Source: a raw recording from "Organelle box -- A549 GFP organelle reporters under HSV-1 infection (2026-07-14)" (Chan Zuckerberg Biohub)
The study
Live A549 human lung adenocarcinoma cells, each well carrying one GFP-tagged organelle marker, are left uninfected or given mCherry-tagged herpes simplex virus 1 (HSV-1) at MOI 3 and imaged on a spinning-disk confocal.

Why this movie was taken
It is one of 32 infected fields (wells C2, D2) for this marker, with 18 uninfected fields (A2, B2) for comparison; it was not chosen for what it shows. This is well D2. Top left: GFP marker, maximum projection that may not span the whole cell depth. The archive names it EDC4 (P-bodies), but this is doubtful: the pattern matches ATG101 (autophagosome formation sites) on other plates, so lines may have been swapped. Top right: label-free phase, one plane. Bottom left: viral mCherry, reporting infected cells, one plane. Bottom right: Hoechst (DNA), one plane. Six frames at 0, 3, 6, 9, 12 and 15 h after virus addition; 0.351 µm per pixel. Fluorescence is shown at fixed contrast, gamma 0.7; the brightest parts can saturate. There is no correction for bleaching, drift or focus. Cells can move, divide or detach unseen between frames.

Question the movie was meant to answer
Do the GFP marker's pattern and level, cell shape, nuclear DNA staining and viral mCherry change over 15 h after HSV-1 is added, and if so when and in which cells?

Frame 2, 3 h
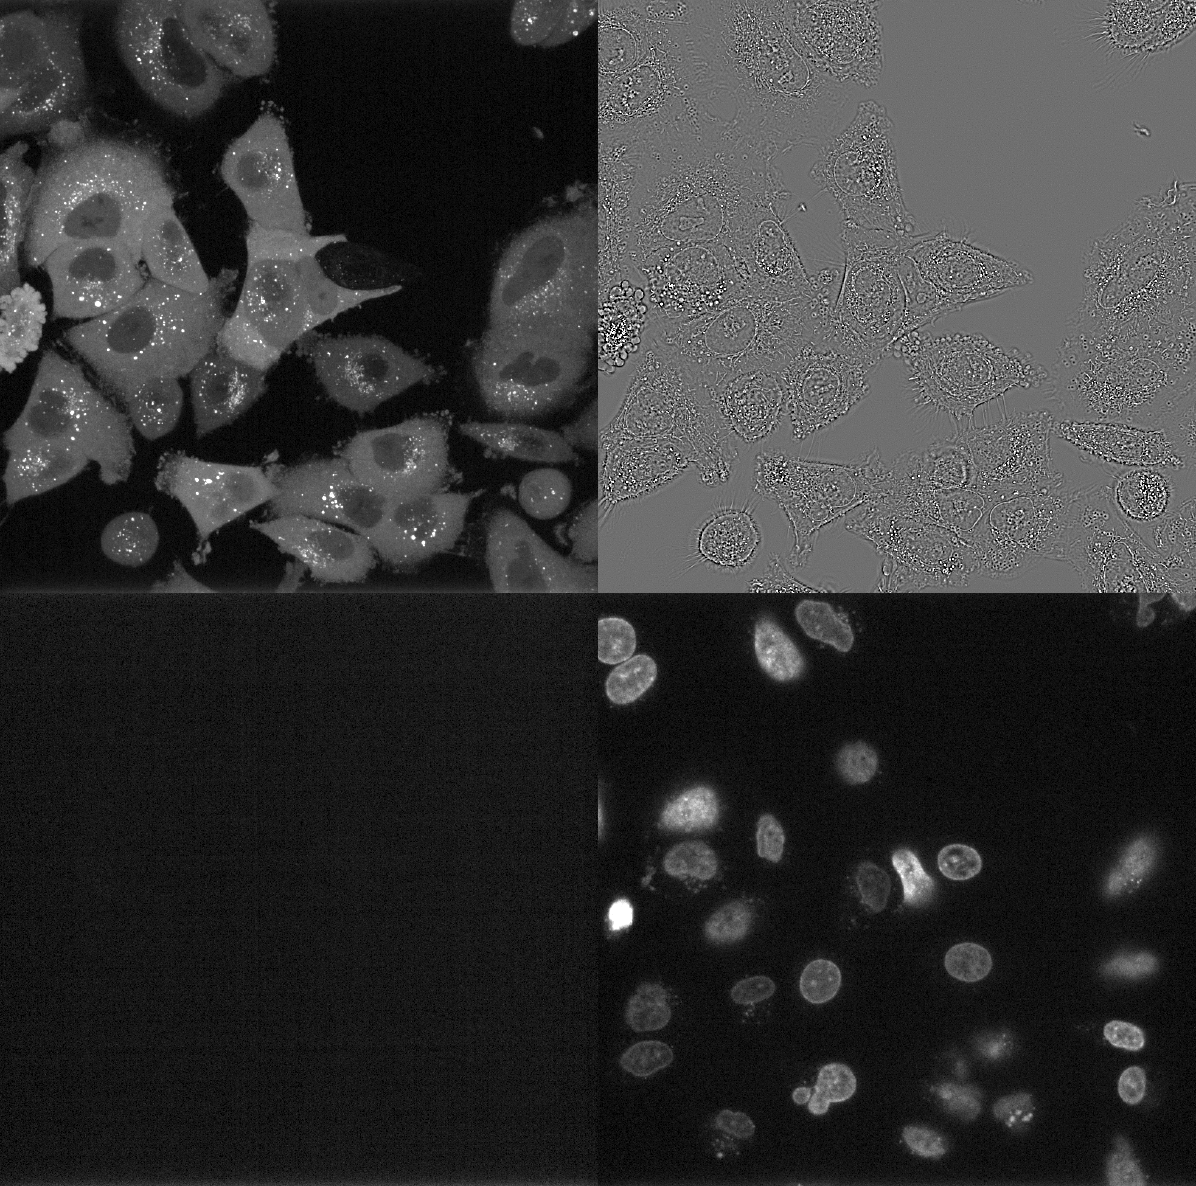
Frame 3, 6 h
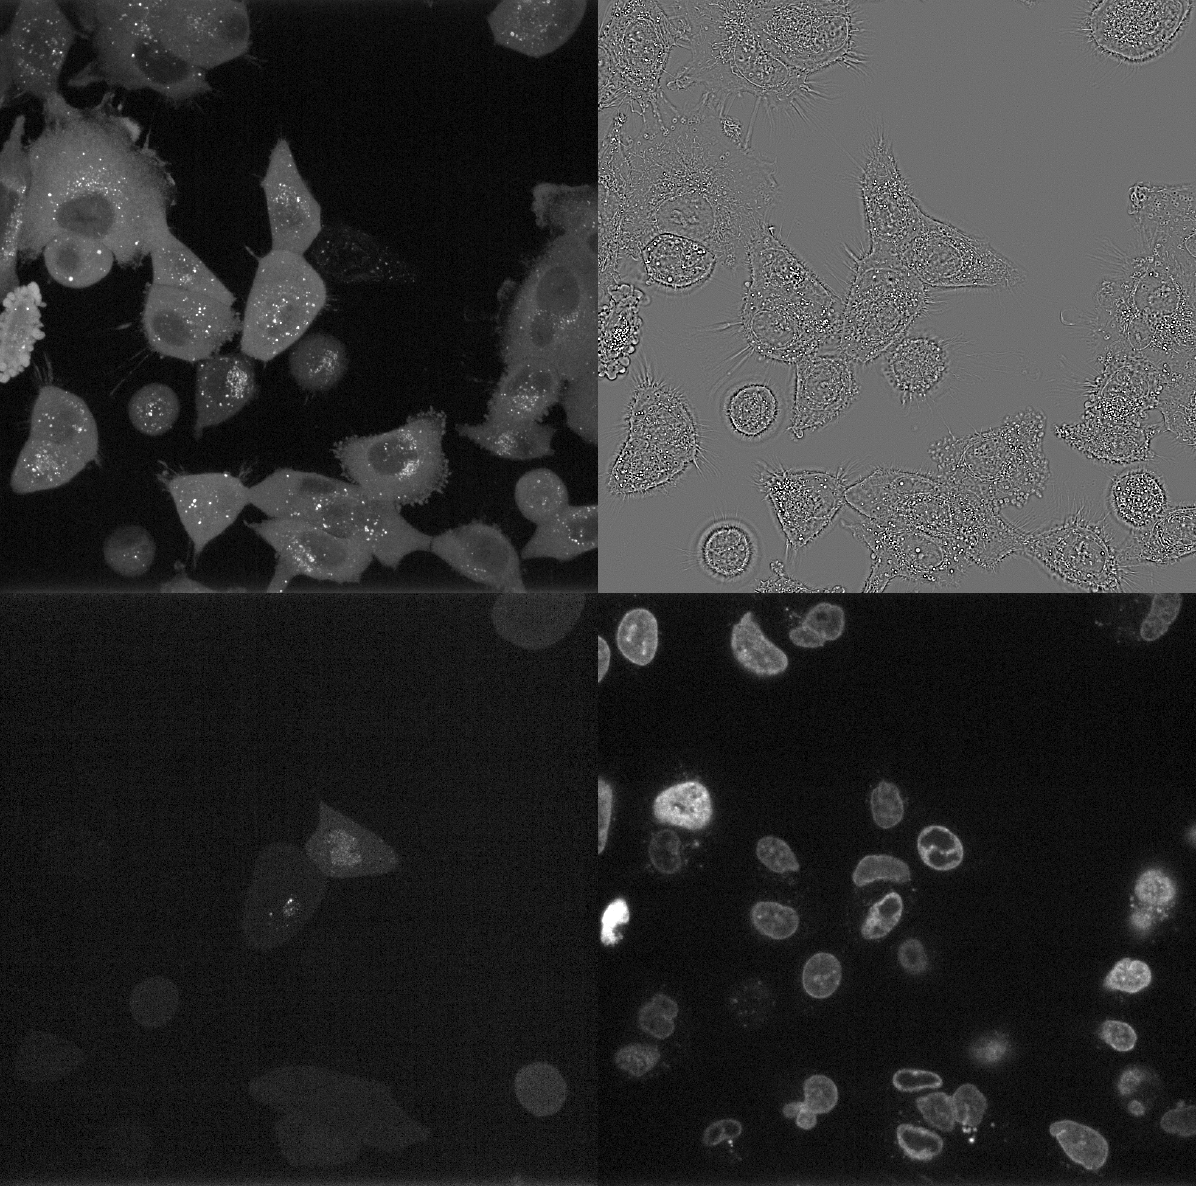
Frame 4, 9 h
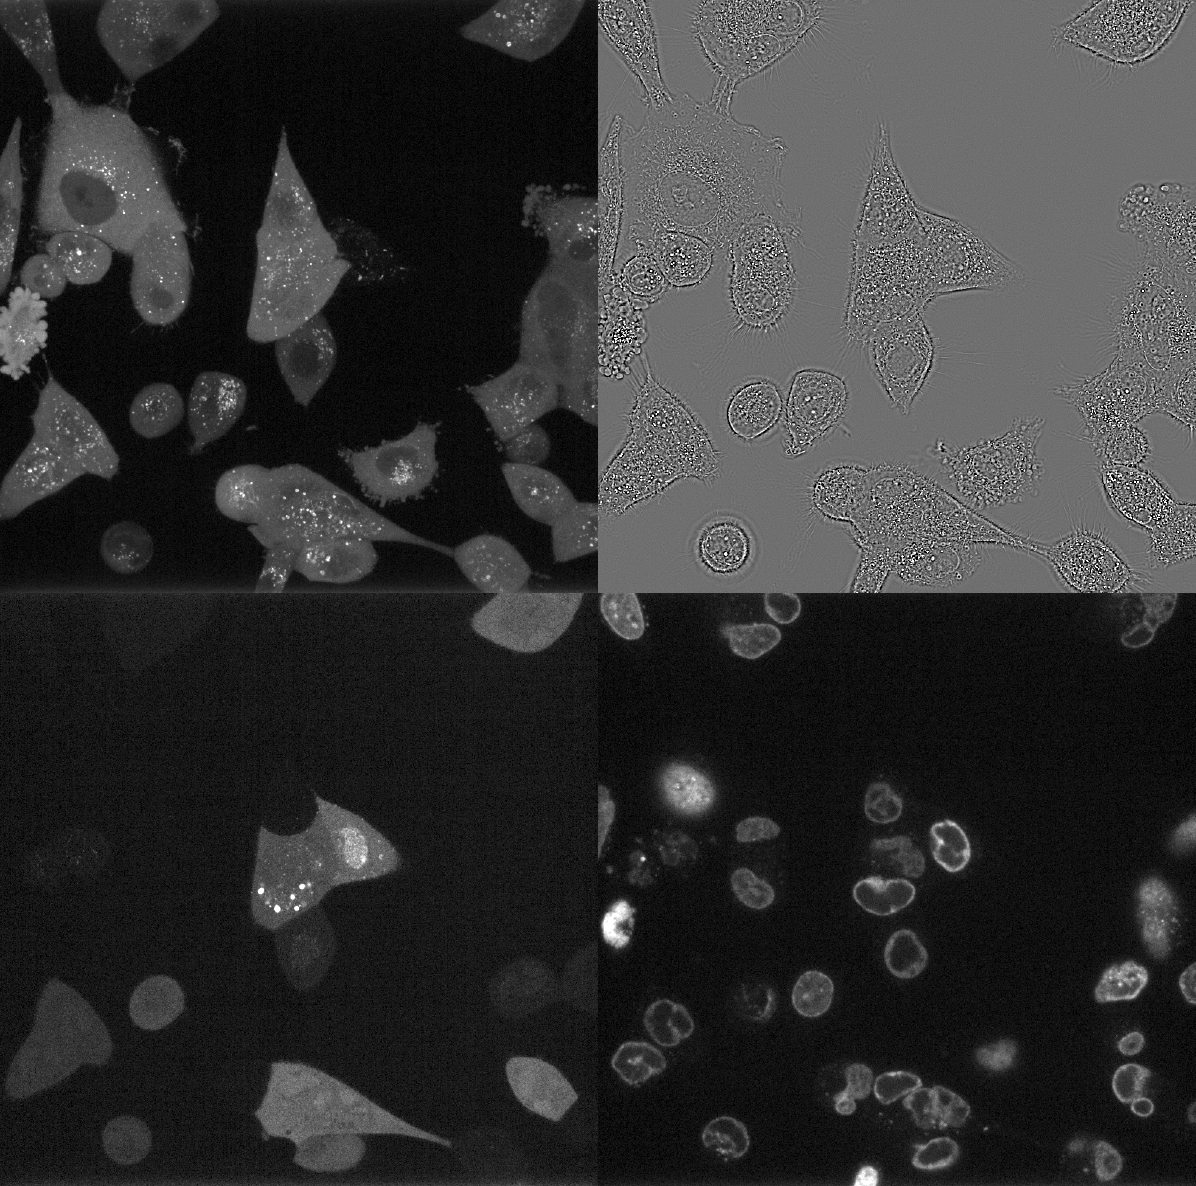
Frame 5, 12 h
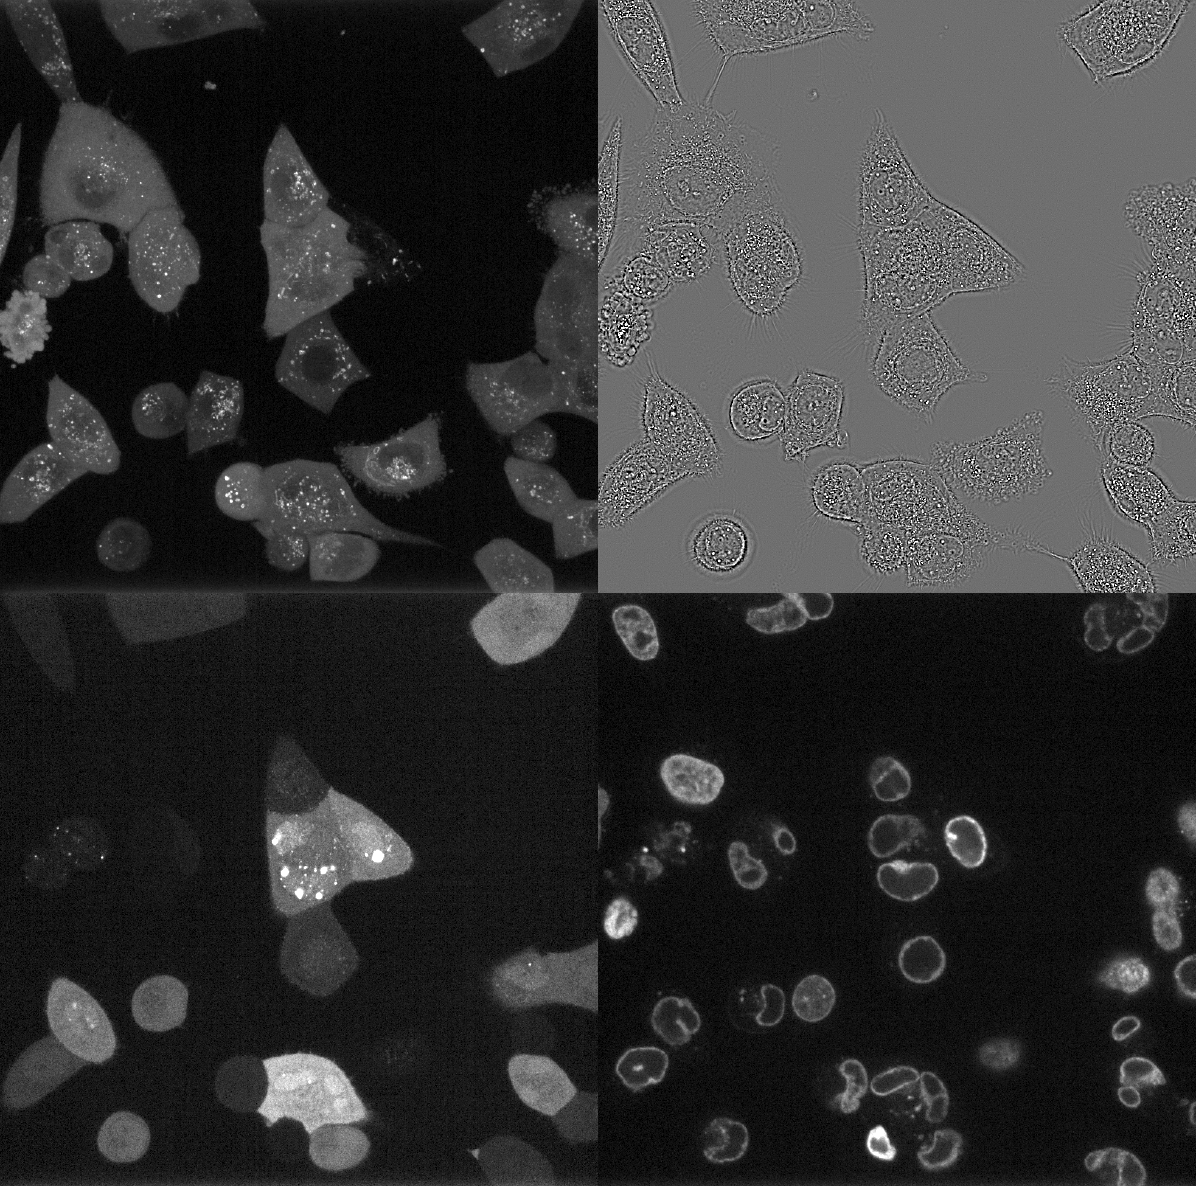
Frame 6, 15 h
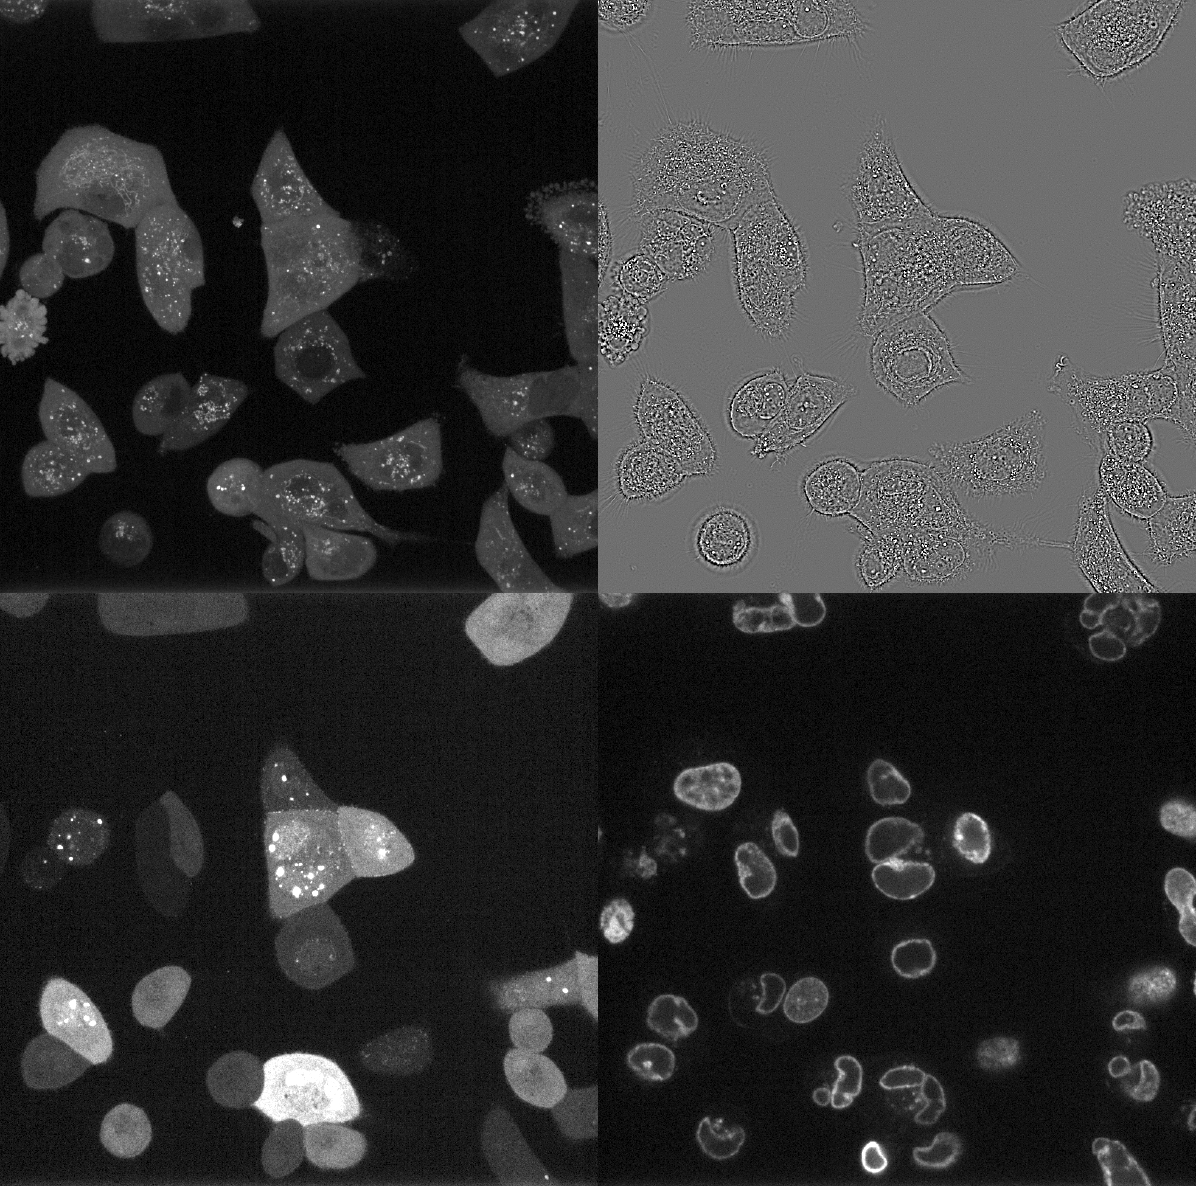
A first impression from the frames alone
GFP marker goes from scattered puncta to a perinuclear meshwork in a cell with no clear mCherry. Seen: through 9 h this cell has a smooth cytosol, a dark nucleus and separate puncta. At 12 h puncta lie over the nuclear area, and at 15 h fine threads and dots form a dense mesh beside and over the nucleus while the cell contracts. Its chromatin stays textured and it has no clear mCherry. No other cell in the field shows this pattern. Neither ATG101 nor EDC4 is expected to form a network (established knowledge). Inference: a late autophagy or stress response in a cell that is resisting infection or infected below detection, or recruitment of the marker to ER, mitochondria or filaments. Cell contraction could also crowd existing structures in projection.

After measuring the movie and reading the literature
Green dots briefly become threads in virus-exposed cells
In seven cells across four herpes-exposed fields, a green-tagged protein normally seen as scattered dots lay along fine threads around the nucleus, usually in a single 3-hour frame; no clear case was seen in two uninfected fields, and what the threads are and whether the virus causes them are untested.

What could not be tested comes first. There is no tubulin, ER or vimentin channel, no z-stack and no confirmed line identity; scoring was by unblinded eye, because every automated detector failed its positive control. Cause and mechanism are therefore open.

What is seen: a large cell in D_2_5 holds the marker as dots until 12 h and as a net of fine threads at 15 h. Several threads are single continuous lines, absent from the other channels. Its mCherry is 1.7±1.0 units at 15 h, not detectable, and its chromatin is not marginated.

The claim that no other cell does this is wrong. Clear threads occur in 7 cells, in 4 of 4 infected fields; outside the discovery field, 4 cells in 3 of 3. The clearest, D_2_11 at 12 h, has a basket around the nucleus and only dots at 9 and 15 h. Of six events with a later frame, four show only dots in the next, one keeps a short thread and one an arc. Two uninfected fields gave no clear case, though a few cells had ambiguous ribbons or rods. Per nucleus-frame this is 8/368 against 0/262 (p=0.024), but at the proper unit it is not significant: by field p=0.067, by well p=1/6.

Timing is suggestive only. In four of six trackable events the mesh is at or before the first detectable mCherry; one follows it by a frame, and one is clearly later. Many cells turn red in those hours and I did not measure the base rate. All six trackable cells are or become red, which weakens 'resisting infection' as a general reading but does not settle the target, which has no later frame.

Against my reading: filament measures did not rise in infected cells, and the target's own path score did not rise (0.072 to 0.065). Hoechst focus shifted near the mesh in the target and in C_2_5 a, so a projection that does not span the cell could make lasting threads look brief. It stayed sharp in D_2_11 a, C_2_5 b and C_2_3 a. Projection can overlay dots, but is unlikely to draw the single long threads and basket; infected cells are also sparser and rounder, which may ease detection.

The nearest opened papers show HSV-1 bundling microtubules around the nucleus (PMC7948757) and ICP0 dispersing them (PMC2882321). Microtubules, or membranes along them, are my leading guess; tubulated membrane is nearly as likely. What remains new is only this marker on such threads. Confirm the line, score all 50 fields blind using the z-stacks, then image every 10 minutes with tubulin and ER markers.

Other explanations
1. Tubulated membrane (ER, Golgi, endosome) recruiting an ATG101-containing complex, about 30%. For: ULK complex forms on ER tubulovesicular regions (PMC4987534, abstract only); target's tangle with dots on it. Against: smooth arcs and basket elsewhere. Not separable here.
2. Intermediate-filament collapse, about 10%. For: cage shape. Against: gone in 3 h in 4 of 6.
3. Focus or projection coverage: existing threads enter the projected slab in one frame only, about 15%. For: Hoechst focus shifts in the target and C_2_5 a; dots over the nucleus at 12 h; projection may not span the cell. Against: Hoechst sharp throughout in D_2_11 a, C_2_5 b, C_2_3 a. It could explain the brief duration even if the threads are real.
4. Contraction crowding ordinary dots, about 5%. Against: single resolved threads; D_2_11 a changes shape little.
5. Rare normal or stress event unrelated to virus, easier to see in sparse, rounded cells, about 15%. For: ambiguous uninfected cells, two control fields only, unblinded, density and shape differ between conditions. Against: 0 clear cases.
6. Bleed-through or splicing, <2%: threads absent in mCherry and Hoechst and in neighbouring cells of the same frame.
7. First reader's 'resisting infection': not excluded for the target; all 6 trackable sister cells are or become mCherry-positive.
(Rivals 3-5 may overlap with each other.)

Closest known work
Nearest opened: PMC7948757 (passages): in HSV-1-infected fibroblasts microtubules leave the MTOC and form thick bundles around the juxtanuclear region at stage 2-3. Same: virus, perinuclear linear reorganisation. Differs: tubulin stain, HFF cells, bundles shown at late stages, no host autophagy/P-body marker, no one-frame transient.
PMC2882321 (opened, passages): ICP0 disperses microtubules into globules; RING-mutant ICP0 leaves bundles encircling the nucleus; ICP0-GFP is transiently in linear cytoplasmic structures. Same: lines then dots. Differs: Vero cells, viral ICP0 and tubulin.
PMC4987534 (not opened, abstract): ULK1 puncta on ER tubulovesicular regions; no infection, no network.
PMC12187132, PMC7337493 (not opened, abstracts): ULK complex assembly; no infection.
Left as new: only that this GFP marker (ATG101 or EDC4, unconfirmed) was seen on perinuclear threads in 7 cells of HSV-1-exposed wells. Searches found no such report; they cover titles/abstracts of open papers only.

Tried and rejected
Five automated detectors (ridge skeletons, oriented line opening, clipped oriented filters, windowed ridge density, minimal-cost paths) missed or under-ranked the visible target and fired on cell borders, retraction fibres and dot chains. Windowed density ranked two true mesh cells (C_2_5 b, D_2_11 a) first and second, but gave the target only 41 against 130 and ranked uninfected borders high. Path scores did not separate conditions. They neither support nor refute. Rejected: uniqueness to one cell; crowding alone. Not run (call limit): blinded scoring, mCherry timing base rate, cell-level denominators; not available: z-stacks, marker co-stains. Not opened: 28 infected and 16 uninfected fields. Control 0 h frames and most 0-6 h infected frames were not closely inspected.

